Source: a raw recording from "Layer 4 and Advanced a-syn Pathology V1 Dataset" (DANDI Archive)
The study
Alpha-synuclein preformed fibrils, which seed Lewy-like aggregates, were injected into mouse primary visual cortex (V1), and neuronal calcium was imaged there in vivo: layer 4 at 3-6 months, and another mouse line at a later stage.

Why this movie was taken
It is one of many runs collected to follow V1 activity after injection; it was not chosen for its content and may be uneventful. It shows live Scnn1a-Cre:GCaMP8s mouse 1270, 6 months after injection, in a spontaneous run (no stimulus times given). The file does not say whether this mouse got fibrils or was a control. Two-photon imaging of GCaMP8s, mainly in layer 4 excitatory neurons; it brightens when they fire and does not label aggregates. Left: fluorescence, fixed contrast. Right: dF/F in the same field against each pixel's 30th percentile in this clip, 0% (black) to +58% (white); fine speckle is noise, embossed edges are tissue motion. Raw frames 1611-2210 of 3000, at 10 Hz, 4 averaged per frame (0.4 s), so brief events are blurred. Clip time 0-59.6 s. Rigidly aligned (shifts up to 1 px), smoothed; bleaching not corrected. Scale not recorded; picture may be rotated or mirrored.

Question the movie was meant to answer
Without a set stimulus, which cells in this field change in calcium signal, when, and are the changes isolated or shared?

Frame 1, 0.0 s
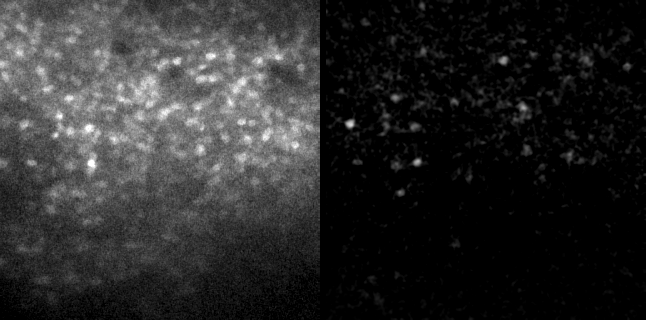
The field holds mainly layer 4 excitatory neurons of mouse V1, packed as small, closely spaced cell bodies among fluorescent neuropil, with a few dark gaps that are probably blood vessels. Layer 4 neurons normally receive visual input from the thalamus, excite one another, and pass activity on to layer 2/3. When they spike, calcium enters through voltage-gated channels and binds GCaMP8s, which brightens and then fades as calcium is cleared. Alpha-synuclein is mostly a presynaptic protein, so seeded aggregates could alter transmission or excitability; however, GCaMP cannot show aggregates, and this mouse's treatment is unknown. The run asks what these cells do without a set stimulus, when ongoing thalamic and recurrent input and arousal probably drive them.

At the start, the population is sparsely active. About half a dozen scattered somata stand clearly above their own baselines, while most of their neighbours do not. The strongest relative rise belongs to a cell of only moderate raw brightness, and many bright cells show little change, so resting brightness, which also depends on expression and focus, is a poor guide to firing. The dim, sparsely labelled side shows little, but weak signal there limits detection. One frame cannot tell whether the active cells rose together or are fading from separate earlier events.

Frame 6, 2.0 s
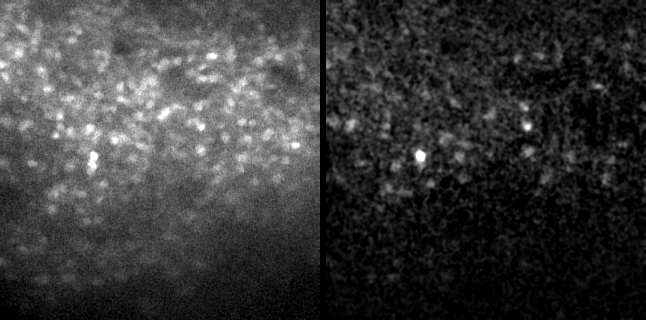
The layer 4 neurons fire in small staggered sets rather than as one population. By 0.4 s several scattered cells rise together: one that was only weakly active jumps to the top of the scale and stays high through 1.2 s, while at least three others, mostly on the opposite side, roughly double or triple their signals. The strongest then fades as a close neighbour rises at 1.6 s. On the opposite side, another soma begins to brighten at 1.2 s and by 1.6 s is maximal, where it remains. It lies against a bright cell that does not share its jump, so the rise is in a separate soma. The cell strongest at the start persists to about 1.2 s and then declines.

Abrupt rises with slower falls fit spike bursts followed by calcium clearance and tapering firing. The common onset at 0.4 s could reflect shared thalamic or recurrent drive, and the later starts more private input. Close neighbours firing in turn does not show that one excited the other.

A faint, diffuse rise builds from 0.8 s and reaches about 6% by 2.0 s, strongest on one side of the field. The cells keep the same pattern beneath it, so neuropil calcium is likelier than a focus change.

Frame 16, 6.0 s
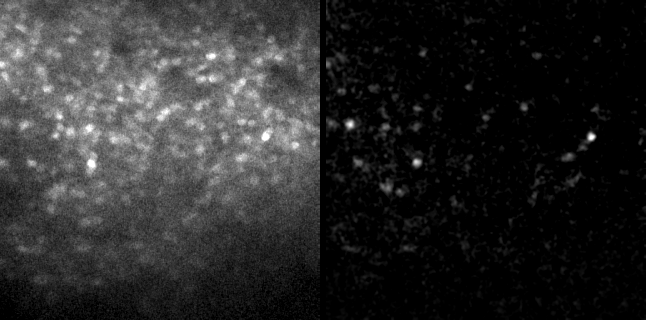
The layer 4 neurons shift from staggered firing to a broad, partly shared episode with two crests. At 2.4 s about two dozen somata on both sides of the field are raised, including one far from the earlier active cells that jumps to the top of the scale and stays there to nearly 6.0 s. Many weaken around 3.2 s, then strengthen again, each with its own timing, to a second crest at 4.0-4.4 s, when several reach the top of the scale. The soma that was maximal at 2.0 s fades over this time, while its touching neighbour climbs to maximum by 4.4 s.

Scattered cells rising together suggest common thalamic, recurrent or arousal-related drive, with local inputs deciding which cells cross threshold. Repeated bursts must sustain the longest signals, because GCaMP8s decays within a fraction of a second in mouse V1 (PMC10060165). The neuropil signal crests with the cells, at about 12% and 11%, then drops to baseline by 4.8 s, while many somata remain bright. Shared input probably waned faster than firing in the most active cells.

By 6.0 s most have faded, leaving three clearly active, so the shared recruitment lasted about 2.5 s.

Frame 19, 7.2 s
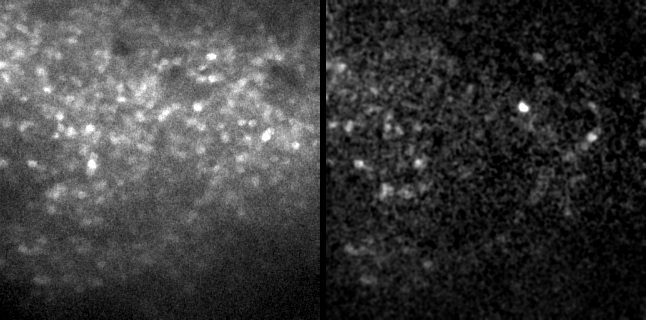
The layer 4 population quietens, then enters a second, weaker shared rise. By 6.4 s one of the three cells still active at 6.0 s has lost about a third of its signal, as expected if its spiking slowed and calcium was being cleared; the other two decline more slowly and unevenly.

From 6.8 s a diffuse rise spans much of the field and strengthens at 7.2 s, while a small group of neighbouring somata brightens above it. Common input or arousal could raise calcium in many dendrites and axons while bringing only a few cells to strong firing. The rise is strongest on the side where this group lies and weak on the other, and the pattern of cells stays the same, so neuropil calcium explains it better than a change of focus, although a small axial shift cannot be excluded.

Against this background, one soma jumps from weakly raised at 6.8 s to the top of the scale at 7.2 s and brightens clearly in raw fluorescence. Its neighbours do not match it, so this is probably its own spike burst. A distant soma rises more modestly at the same time.

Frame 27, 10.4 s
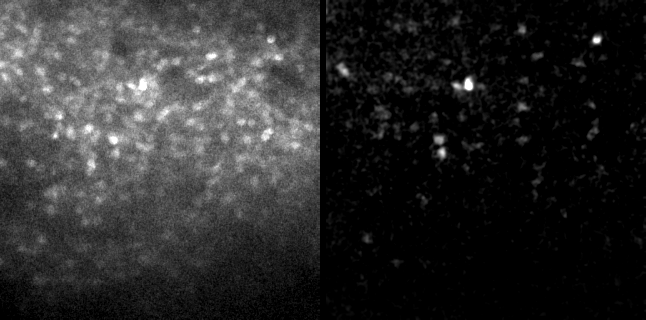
The layer 4 neurons return to staggered firing, which then gathers into a small cluster. By 7.6 s the diffuse rise and most of the modest somatic rises have collapsed, so that shared input was brief. The strongest cell of that moment instead stays high to about 10.0 s and drops by 10.4 s. GCaMP8s clears within a fraction of a second (PMC10060165), so this cell probably kept spiking.

By 8.4 s separate cells on the same, densely labelled side brighten; one reaches the top of the scale by 8.8 s and stays active through 10.4 s. A central soma builds from 8.4 s and is maximal by 9.6 s, when a touching neighbour and a nearby pair of adjacent somata also rise steeply, to peak at 10.0 s. Both members of the pair were much weaker at 9.2 s.

The diffuse signal also rises at 9.6-10.0 s, and by 10.0 s it is strongest around this central group, which suggests shared local, recurrent or thalamic input to a few cells and their processes, though it does not prove coupling. At 10.4 s it collapses and the pair fades while the central cell persists, supporting cell-specific activity.

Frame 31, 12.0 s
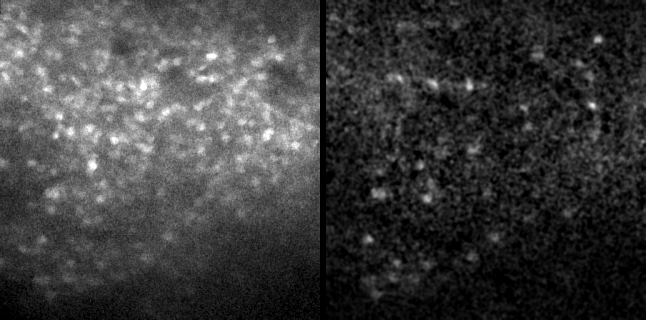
The layer 4 neurons that led the last cluster fall back towards baseline, and no equally strong group replaces them. The upper cell of the adjacent pair is nearly gone by 11.2 s and its partner by 12.0 s. The central cell stays near maximal until 11.2 s, then fades, as expected if its spiking slowed or stopped and calcium was cleared. The far soma instead dips at 10.8 s and recovers by 11.6 s, probably with renewed spikes.

At 11.2 s a broad rise begins across the field and builds to about 8% at 12.0 s, with modest somatic signals appearing together on the formerly silent, dim side. Arousal or shared input to many dendrites and axons could cause this. The modest somatic signals partly include the surrounding neuropil light, so they do not all mean firing. The picture also steps sideways by about a pixel at 11.2 s, which changes some outlines, but such a small shift cannot brighten the whole field. A soma that brightens sharply at 11.6 s and weakens by 12.0 s is a better candidate for a brief burst.

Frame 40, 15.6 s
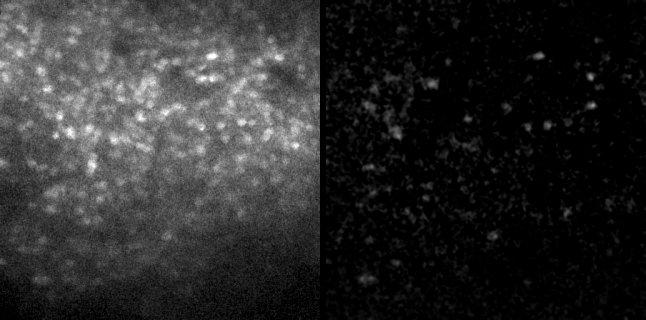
The layer 4 population settles into weak, scattered activity, with no strong shared episode. The broad rise from 11.2 s is still present at 12.8 s but collapses by 13.2 s, and most of the modest somatic signals on the dim side fade with it. Falling shared input is a sufficient explanation, because GCaMP8s in mouse V1 loses half its signal in roughly 0.14 s after stimulation ends (PMC10060165), so one 0.4 s frame is long enough. The diffuse signal returns more weakly at 13.6 and 14.8-15.2 s, with a different part of the field leading at 13.6 s.

The clearest individual event is a soma that brightens at 12.8 s, is much weaker at 13.2 s and nearly gone by 13.6 s, probably after a short spike burst. A few others, including one raised by 12.8 s and two near neighbours on the opposite side seen from 13.6 s, hold low signals through 15.6 s despite the changing background. That outlasts the sensor's decay, so they probably keep firing sparsely, though a slow axial drift could contribute.

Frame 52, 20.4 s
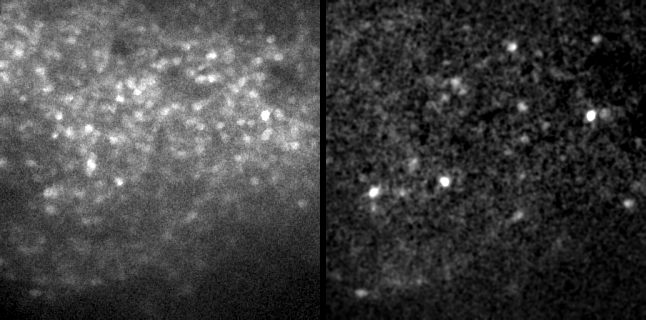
The layer 4 neurons move from isolated bursts to a small neighbouring group, then to several strong signals at scattered sites. One soma is maximal at 16.4 s, clearly weaker by 17.2 s and nearly gone by 18.8 s; this tail is longer than the sensor's own decay, so its firing probably tapered rather than stopped at once. Another cell, already faintly active, peaks at 16.8 s and fades more slowly.

By 18.8 s three close neighbours are raised together. They persist at 19.6 s against a dark background, favouring real activity, probably through shared local or thalamic input, then weaken. Another soma, modest from 17.2 s, builds unevenly to maximum by 20.4 s, probably through repeated firing that intensifies.

At 20.4 s two distant somata also reach the top of the scale, and another brightens strongly. One of the two had been climbing since 19.2 s and the other began at 20.0 s, so they did not all start together. A diffuse rise of about 9% accompanies them, strongest on the dim side, consistent with common input. The tissue slips sideways by about a pixel in this frame, enough to distort outlines but far less than a soma's width.

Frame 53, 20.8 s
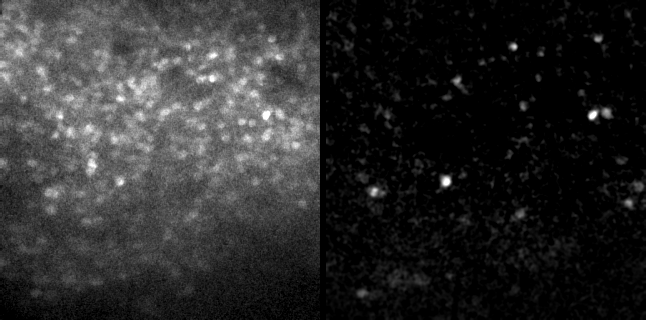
The strongest layer 4 neurons keep their calcium signals while the diffuse signal around them vanishes, so much of the activity at 20.4 s was cell-specific. By 20.8 s, two widely separated somata are still at the top of the scale. The soma close to one of them strengthens slightly, probably through its own spikes, although a small shift in position could add to this.

The third maximal soma drops by about a third and looks uneven. Calcium clearance after a short burst can explain the fall; its altered outline coincides with the tissue sliding back by somewhat under a pixel.

The neuropil across the densely labelled region falls to baseline or below within 0.4 s, while the dim side keeps a faint signal. A sudden end of shared input would do this, since GCaMP8s in mouse V1 loses half its signal in roughly 0.14 s (PMC10060165), and the dim side, where the rise had been largest, would be last to return. A focus change would brighten some cells while dimming others, and that is not seen, though a small axial movement could add to the drop. The surviving signals support genuine co-activity in a few distant cells, but they do not establish a common input.

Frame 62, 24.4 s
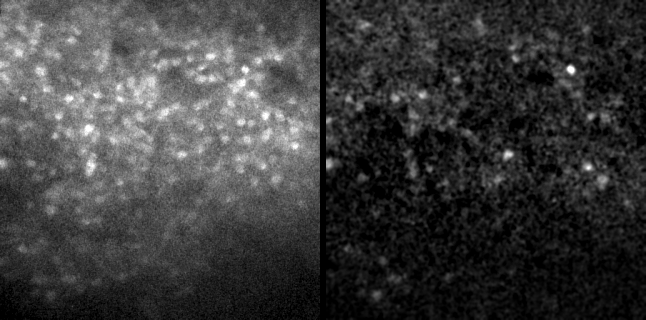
The layer 4 neurons that dominated the last episode fall quiet, and a much wider set begins to rise. By 21.6 s both somata that were maximal at 20.8 s have roughly halved as spiking slows and GCaMP8s releases calcium. Each keeps a weak residual signal to about 23.2 s, perhaps from sparse continued spikes. An upper soma strengthens at 22.4 s with little matching activity nearby, after a brief diffuse rise at 22.0 s that is gone within 0.4 s. At 23.6 s a small dim-side group brightens in an otherwise dark field, so it is not simply part of a diffuse rise.

At 24.0 s a central soma, faint at 23.2 s, brightens strongly, then weakens slightly by 24.4 s. A far soma takes the opposite course, strong at 24.0 s and maximal at 24.4 s, with a clear raw increase. These offset peaks suggest separate spike bursts, even if shared input raised both cells' excitability.

They belong to a broad recruitment: about ten active somata at 23.6 s become more than twenty by 24.4 s, while the neuropil rises from below baseline to about 7%. Common input or arousal is the likely cause. The smallest somatic rises partly include neuropil light.

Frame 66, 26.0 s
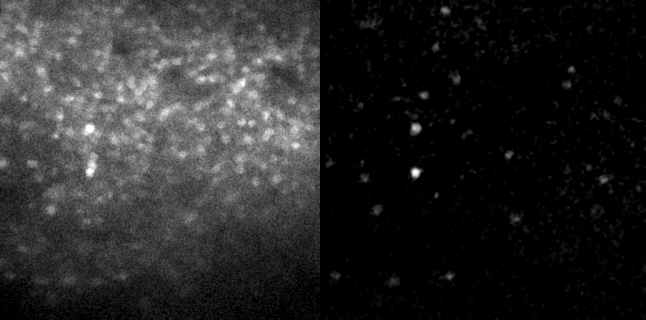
The layer 4 neurons reach a broad shared peak, then all but a few fall quiet. At 24.8-25.2 s nearly thirty somata spread across the field are raised together, with the neuropil up about 10%, so common thalamic, recurrent or arousal-related drive is likely. Within it each cell keeps its own timing. The far soma that was maximal at 24.4 s stays so at 24.8 s, then fades. A soma on the opposite side rises abruptly at 24.8 s and declines from 25.2 s, fitting a short burst.

At 25.2 s the lower of two stacked somata jumps to the top of the scale, another near the field's upper border peaks, and the central cell, dimmer at 24.8 s, recovers, probably through renewed spikes. A bright cell above the stacked soma begins to rise at the same time and strengthens slightly at 25.6 s. These two remain prominent at 26.0 s, so they probably keep spiking after the shared drive ends.

The neuropil signal drops to baseline at 25.6 s and below it by 26.0 s, as expected if synaptic input waned. Three weak signals on the dim side outlast this loss, making background brightening alone an unlikely explanation.

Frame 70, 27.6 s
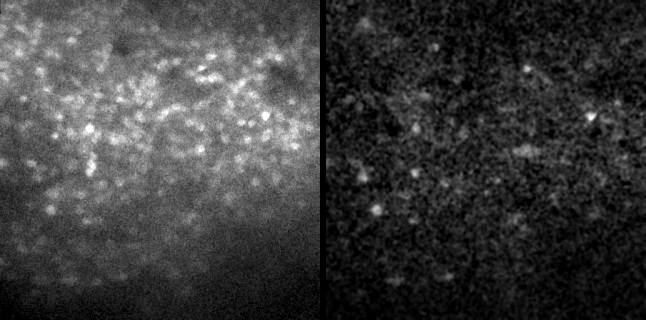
The layer 4 neurons hand activity to a new, scattered set of cells while the last pair lingers. Both dominant somata step down by 26.8 s but then hold a steady, intermediate signal through 27.6 s instead of returning to baseline. GCaMP8s would have decayed by then, so they probably continue to fire sparsely, although part of the later level comes from the brightening neuropil around them.

Meanwhile a soma on the same side, near the dim region, builds from 26.8 s and is strong by 27.2 s. On the opposite side, another climbs stepwise from 26.4 s to near maximal at 27.6 s and clearly brightens in raw fluorescence. This gradual climb fits repeated spikes better than one burst. A third appears at 27.2 s and strengthens.

The diffuse signal returns at 26.8 s, holds at 27.2 s and fills the field by 27.6 s, when it is about 8%. This build-up over three frames, with the same cells visible beneath it, is most plausibly shared neuropil drive, perhaps from arousal. A patch wider than one soma could be adjacent cells, processes or motion.

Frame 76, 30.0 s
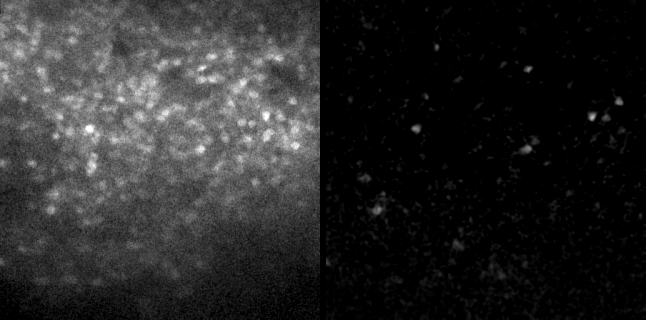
The layer 4 neurons reach a brief multi-cell peak as the diffuse rise crests, then wind down. At 28.0 s a soma active since 27.2 s peaks, others brighten in different parts of the field, and a neighbour of the strong far soma joins it. One cell, modest at 28.0 s, peaks only at 28.4 s, when several others are already weakening. Shared drive probably raised excitability, with each cell's own inputs setting when it fired.

That late cell fades over about 1.6 s and is nearly gone by 30.0 s, several times longer than the sensor's decay, so its firing probably tapered off. The strong member of the far pair drops by more than half by 29.2 s and partly returns at 29.6 s while its neighbour simply fades. The background falls as it returns, so renewed spikes explain this better than common movement.

The neuropil signal thins gradually from 28.4 s and falls below baseline at 30.0 s, consistent with waning shared input. A bright soma and a few others survive this, supporting continued activity. The wide patch now narrows towards one soma beside a smaller spot, favouring adjacent cells or processes.

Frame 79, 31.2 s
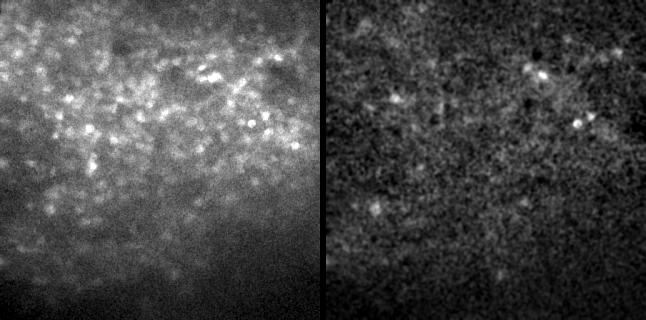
The layer 4 neurons first go almost quiet, then a different few fire as one of the strongest broad rises so far begins. By 30.4 s the somata that outlasted the last episode have all weakened, fitting reduced spiking and calcium clearance.

At 30.8 s three other somata are only faintly raised. By 31.2 s two of them, in separate parts of the densely labelled region, approach the top of the scale and brighten clearly in raw fluorescence, while the third, on the opposite side, rises strongly. Their shared onset suggests common drive bringing a few cells to burst.

The neuropil rises in two steps, from about 6% below baseline to 13% above it within 0.8 s, and nearly evenly across the field. This fits a strong shared input, perhaps with arousal. Relatively few somata stand clearly above it, so most layer 4 cells stay near or below threshold. A dark patch beside one active cell is a place that stays low while the tissue around it brightens; nothing moves there measurably, so the bursting cell beside it is probably real, although its outline still merges with its neighbour's.

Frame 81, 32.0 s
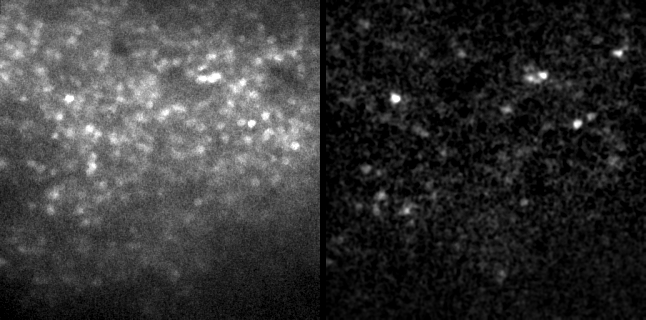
The layer 4 neurons keep a few strong, separate calcium signals, and recruit more, while the broad neuropil rise disappears. The compact soma in the dense region stays at or near the top of the scale throughout, probably through continued spiking, with a weaker neighbour beside it. On the opposite side, the strongly active soma climbs further to maximum by 31.6 s and brightens in raw fluorescence. A distant soma near the field's edge, already rising at 31.2 s, is maximal at 31.6 s and stays high. Rising as the background falls, both signals fit continuing spike bursts better than a general gain in brightness.

The active cell beside the dark patch stays near maximal in place, which supports real firing. Its touching neighbour flares to the top of the scale at 31.6 s, then weakens; with the tissue nearly still, a brief burst is the likelier cause.

The neuropil falls in two steps, from 13% to 10% to about 4%, so the shared rise was short, and waning input is the simplest reason. The patchy, shifting signals toward the dim side are less secure.

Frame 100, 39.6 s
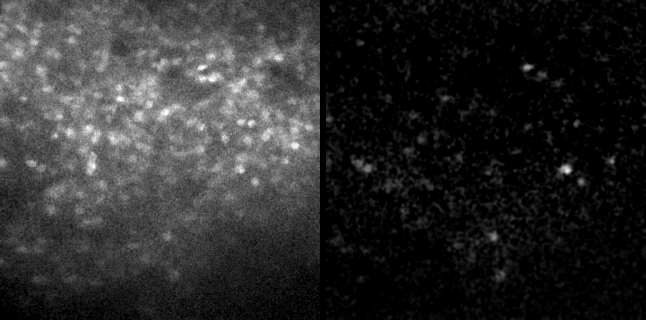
The layer 4 neurons wind down their last co-active episode at different rates, then fire mostly singly or in small groups. The soma near the field's edge barely stands out by 33.2 s, and the soma opposite stays strong through 33.6 s but fades by 34.4 s as a close neighbour brightens and peaks at 34.0 s. The compact soma in the dense region is still maximal at 34.4 s despite a near-black background, so it probably kept spiking before declining by 36.0 s. The upper touching pair dims to a patchy outline.

A soma just above that pair rises at 35.6 s, peaks at 36.0 s, dips at 36.4 s and recovers by 36.8 s, then weakens slowly through 39.6 s; with GCaMP8s this calls for repeated firing. By 39.6 s another soma, faint at 38.4 s, is strong and brighter in raw fluorescence. Its close neighbour was active at 37.2 s, so the two peaked at different times.

Diffuse rises crest at 33.2 s, about 11%, and at 37.2 s, about 8%, and each takes a second or more to fade. At 37.2 s they are joined by modest rises in several somata. The slow fall favours waning shared or arousal-related input.

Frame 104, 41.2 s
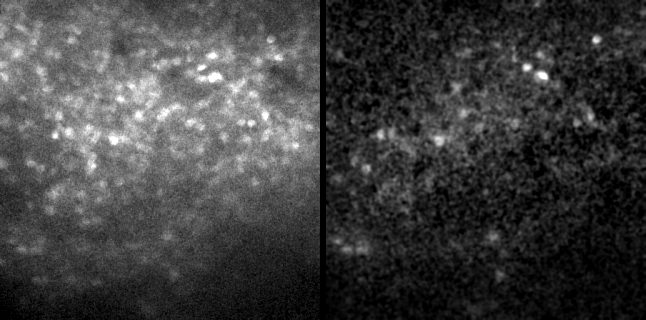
The layer 4 neurons shift from one isolated burst to sustained firing in a different cell, then add several others. The soma strong at 39.6 s fades by 40.0 s and almost disappears by 40.8 s. Its decline begins while the background rises, so slowed spiking and calcium clearance explain it.

At 40.0 s a cell in the upper cluster jumps to the top of the scale and stays there, remaining maximal at 40.8 s in a darker background, so continued spiking is likely. A dark spot beside it is a place that stays low as its surroundings brighten, not a sign of displacement. The neighbour that had been fading since 36.8 s stays modest to 40.8 s, then brightens sharply at 41.2 s, probably with renewed spikes.

At 41.2 s a soma near the field's edge and a central one also rise abruptly and brighten in raw fluorescence. The central cell lies beside another that peaked at 40.4 s. Shared input could link these onsets: the neuropil rises with them and is strongest in an oblique band through the middle of the field, a regional shape expected of local activity rather than a uniform focus change. A small dim-side group builds from 40.4 s and survives the dip at 40.8 s, favouring some real activity.

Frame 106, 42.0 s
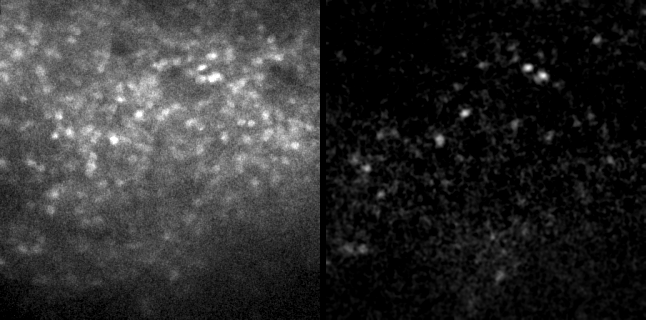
The layer 4 neurons keep a few cells firing and recruit one more while the neuropil signal falls away in two steps. A central soma, already rising at 41.2 s, reaches the top of the scale at 41.6 s against a darkening background and is weaker at 42.0 s. Brightening of the surrounding tissue would not produce this, so a brief spike burst is the likelier cause.

The central cell that rose at 41.2 s dims somewhat but holds through 42.0 s, so its response was not just part of the diffuse brightening. The soma near the field's edge instead fades stepwise to a weak signal, fitting a short burst followed by calcium clearance and tapering spikes, with loss of the surrounding neuropil light adding to the fall.

Both cells of the upper cluster stay strong, probably through continued spiking. The lower one now shows a dimmer companion against it, either an adjacent cell or slight displacement. The dim-side group weakens but persists.

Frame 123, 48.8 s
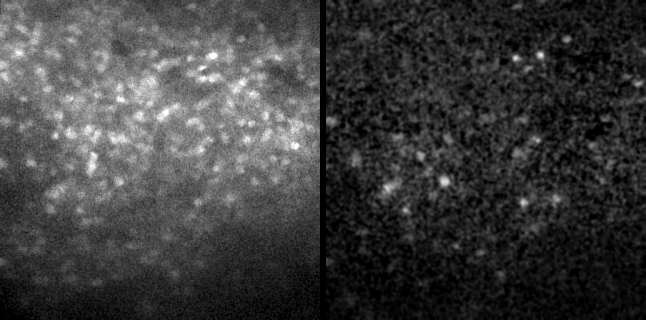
The layer 4 neurons of the upper cluster pass sustained activity from cell to cell. The lower of the two active somata weakens from 42.4 s but keeps an intermediate signal to about 46.4 s. The upper one dips at 42.4-42.8 s, returns to maximum from 43.2 to 46.4 s, then weakens and is faint by 48.0 s. A third soma, just above them, rises by 43.6-44.0 s, is maximal or nearly so from 45.6 to 48.0 s and declines by 48.8 s. Their overlapping but different courses across changing backgrounds fit separate spike trains, perhaps with overlapping local or thalamic input.

The two central somata also end separately: one is nearly gone by 44.4 s and returns only briefly at 45.2 s, while the other lasts unevenly until about 46.4 s, probably with sparse further spikes. Several scattered cells rise at 44.8-45.2 s with a diffuse signal, but most weaken by 46.0-46.4 s; an elongated patch, perhaps two touching somata, persists to 47.6 s.

From 48.0 s a different scattered set rises, one strongly, and it also brightens in raw fluorescence. By 48.8 s a field-wide rise of about 8% accompanies it, probably shared neuropil drive, which also lifts the apparent signal of the weaker cells.

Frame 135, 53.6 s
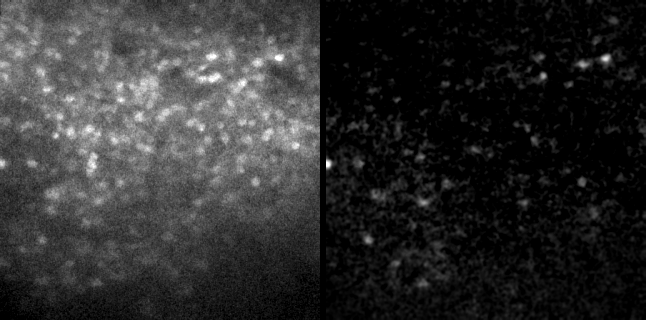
The layer 4 neurons pass activity through several short-lived groups, then keep a few distant cells firing as the clip's largest diffuse signal decays. By 49.6 s two neighbouring somata, quiet at 48.8 s, reach near the top of the scale; one is gone by 50.4 s and the other by 51.2 s, fitting brief bursts, perhaps with shared input. Two close central somata rise together at 51.2 s and fade by 52.4 s, while several upper-cluster cells also become active.

The strong soma from 48.8 s persists to 49.6 s, then drops at 50.0 s while the background is still high, so its own spiking slowed. The elongated patch near it weakens at 50.4 s and returns with the broad signal at 52.0 and 52.8 s, so it probably includes local neuropil or adjacent cells.

At 52.8 s the neuropil rises about 15%, most on the dim side, then falls over 1.2 s as shared input wanes. A pair beside a probable vessel rises with it and remains active at 53.6 s in a nearly black field, although one member peaked at 53.2 s. An edge soma newly reaches maximum as the background falls, favouring real spiking, and a dim-side soma holds steady against this loss.

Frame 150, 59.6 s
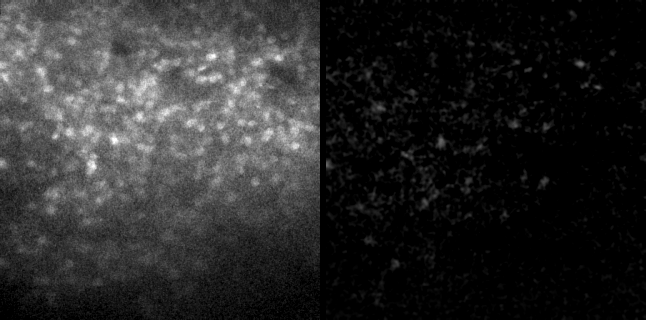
The layer 4 neurons end the clip with a few more separate bursts, then become almost quiet. By 54.4 s signals fall nearly everywhere, and the edge soma declines steadily over 0.8 s, as expected when shared input and spiking stop and GCaMP8s releases calcium. At 55.6 s several scattered somata are strong as a weak diffuse signal returns. Most are weak or gone by 56.8 s, but one in the dense region fades more slowly and the dim-side soma stays strong, so these two probably kept firing.

The pair beside the probable vessel reverses order: the member that was weaker at 53.6 s is near maximal at 56.8 and maximal at 57.6 s with little matching background rise, then fades, fitting its own spike train. The edge soma recovers from 57.2 s, and at 58.0-58.8 s two close neighbours rise together, perhaps through shared input. They are almost gone by 59.6 s.

Across the clip, cell-specific activity in changing small groups is the firmest finding, punctuated by broader episodes in which many somata and the neuropil rise together. These probably reflect shared input, although minor axial movement cannot be excluded. Nothing here reveals a synuclein effect.

